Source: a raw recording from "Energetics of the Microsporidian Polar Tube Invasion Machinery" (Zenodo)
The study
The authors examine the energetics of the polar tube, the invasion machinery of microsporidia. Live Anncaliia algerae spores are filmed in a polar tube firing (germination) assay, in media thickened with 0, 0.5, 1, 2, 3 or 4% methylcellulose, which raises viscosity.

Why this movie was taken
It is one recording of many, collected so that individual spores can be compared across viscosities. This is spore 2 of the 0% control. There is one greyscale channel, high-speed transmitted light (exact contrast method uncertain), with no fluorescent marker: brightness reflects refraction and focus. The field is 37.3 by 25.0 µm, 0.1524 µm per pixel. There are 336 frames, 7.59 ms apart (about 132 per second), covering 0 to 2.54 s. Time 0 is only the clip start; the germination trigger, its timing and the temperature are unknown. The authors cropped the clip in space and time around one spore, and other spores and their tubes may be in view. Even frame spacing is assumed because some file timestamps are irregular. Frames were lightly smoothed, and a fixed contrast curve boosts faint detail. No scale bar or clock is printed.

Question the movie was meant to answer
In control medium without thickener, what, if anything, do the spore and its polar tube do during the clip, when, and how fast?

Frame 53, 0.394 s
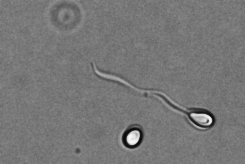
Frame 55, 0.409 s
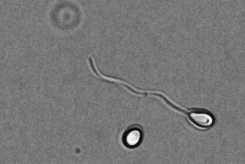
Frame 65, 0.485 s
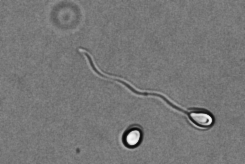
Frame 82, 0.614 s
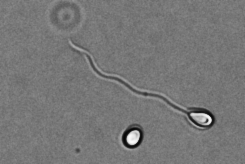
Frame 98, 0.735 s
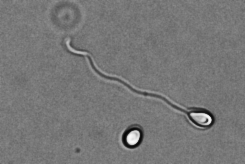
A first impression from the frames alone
The tube seems to settle into one plane segment by segment, and each segment stops moving once it has settled. Seen: the newest tube has a bright core while the older shaft has a dark one, and the boundary between them jumps outward. The outer span turns from bright to dark at about 0.39-0.43 s. The next boundary then sits at an elbow from about 0.65 to 1.19 s, and moves to the following elbow within about 20-40 ms near 1.2 s. Segments that have turned dark hardly swing afterwards, while bright ones keep swinging. Inference: the tube may grow free above the glass and then land or stick in discrete steps. By the end the core is uniformly dark over several bends up to the last elbow. That fits a nearly flat zigzag better than the shallow helix suggested in the notes, because a helix should alternate in focus. If so, surface capture shapes the tube in this assay and adds drag that medium viscosity does not describe.

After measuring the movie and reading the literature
Fired parasite tube drops, flattens, then holds still
In one clip, two of three freshly fired stretches of a microsporidian's tube changed height abruptly, matched the older tube and then held still, but no test here shows that the tube touched or stuck to the glass.

No test in these files can show contact with glass: there is no z-stack, no calibration of contrast against height and no wall marker. Landing and sticking are therefore inference.

Microsporidia infect by firing a hollow tube. The first reader proposed that it settles segment by segment onto one plane. In this single tube, two of three bright spans turned dark: most of 7-10.5 um at 0.40-0.42 s and 20.5-23 um at 1.21-1.22 s. The third stayed bright. Neighbour, ring and speck show no refocusing at either switch. The second span moved 0.31 um in the 57 frames before its whip and 0.017 um in 60 frames once dark, while older shaft moved 0.004 um during the whip.

Several measurements go against the simple account. The tip stretch was dark as it appeared, ahead of bright tube, and inner arches darkened last. Dark shaft at 5 um shifted from 0.12 to 0.31 um, and most of the sideways return at 8.5 um came before darkening. Dark shaft later crept 0.12-0.15 um. The late bright tip jittered no more than dark shaft.

The helix was dismissed too soon. Three depth arches sit between opposite bends of the final path, and early fits give a shared 6.5 um period, 245 degrees apart. Those fits span only two periods and include tracking errors. In cleaner windows the contrast ripple fell from 5.6 to 1.3 and lateral amplitude from 0.231 to 0.207 um. Flattening is plausible, but the image is a projection and saturated contrast or a shift in mean height could exaggerate it. Smoothing, the display curve and cropping could distort amplitudes but not create switches confined to part of the tube.

Other movies help little. All five opened show mixed contrast or defocus; one shows a new span darkening and holding, by eye. Order and flattening were measured in none. In 1% methylcellulose, dark shaft moved 1.2-2.8 um along image rows relative to the spores after correcting a 38.6 px drift; my first report wrongly gave about 5 um. In 2%, bright shaft was nearly still and then shifted. Contrast thus reports height, not attachment.

The drag claim is weak: the eversion models count drag only at the tip. Sideways sweeps near 1 um are outside them, but their cost was not measured.

The nearest paper opened, PMC10942582, reports length and speed in the passages read. What remains new is the switch, its order and the stillness in one tube. An older discharge study could not be read.

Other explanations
1. Free coil relaxing in liquid, no wall (about 35%). For: other tubes hold still with no evident landing; lateral amplitude falls too (0.231 to 0.191 um from f74-80 to the end). Against: the contrast ripple almost vanishes, though saturation or a shift in mean height could do that; the shaft moved 0.004 um beside a 0.52 um whip, which drag alone might allow.
2. Irreversible adhesion (about 25%, within the main explanation). For: stillness near 0.005 um jitter. Against: dark movement and creep; a tube in 2% methylcellulose, nearly still, later shifted.
3. Rotation of the coil swinging spans through focus (about 10%). For: whip at f158-162. Against: no travelling contrast wave along the shaft.
4. Global refocus or stage drift: excluded at both switches here. It does affect other files: spore contrast changes in 0% spores 7 and 10, and 38.6 px drift in 1% spore 5.
5. Contents rather than height changing contrast: unlikely (<5%), since spans also move sideways around the switch.

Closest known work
Nearest opened: PMC10942582 (keyword passages), same dataset and species; it measures length and speed. Left as new is only the height switch, its order and the later stillness in one tube.
PMC7526891 (opened, passages): live A. algerae firing under a coverslip; kymographs from straightened tubes; hooked ends in complete and straight ends in incomplete firings; no settling found.
PMC10931468 (opened, passages): firing kinetics and ultrastructure in V. necatrix; its helix is of ribosomes inside the tube.
PMC10468886 and PMC10381864 (opened, passages): reviews; helix terms found concern the coil in the spore. Both cite Frixione et al. 1992, not available here. I recall wavy or helical tip paths being described there; untested, so the coil itself may be known.
PMC5413088 (search listing only): PTP4 and host-cell infection, a lead for stickiness.

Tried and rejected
CORRECTION to my first report: I gave the dark shaft in 1% spore 5 as sweeping about 5 um. That was mostly field drift. Spores moved 38.6 px between f70 and f140, which I had overlooked. Over those frames the dark core at rows 200, 220, 240 and 255 moved 29, 29, 31 and 20 px, so relative to the spores it moved 7.6-18.6 px the other way (about 1.2-2.8 um along image rows). It stayed dark, but this rests on one patch registration, and the sideways component is smaller.

Tracing passes in checks lost the tube; replaced by checks. A check still has path errors at weak-contrast arches (12-14 um to f71), which median filtering may not remove, so the early lateral amplitude of 0.29 um and the 245 degree phase are not relied on alone.

Stillness as proof of bonding: rejected, since other tubes are comparably still. In 2% spore 4 the bright core moved 0-1 px over f260-282, then up to 3 px over f282-288 with its speck shifting under 0.7 px.

Landing as the cause of slowing: not claimed. Growth fell from 76 to 33 um/s near f54 and to 1.3 um/s later, but firing slows anyway and lengths are projections. The 14 um/s burst at f157-165 may be the tip tilting into the image plane.

0.5% spore 9 was only viewed; no wall identified.

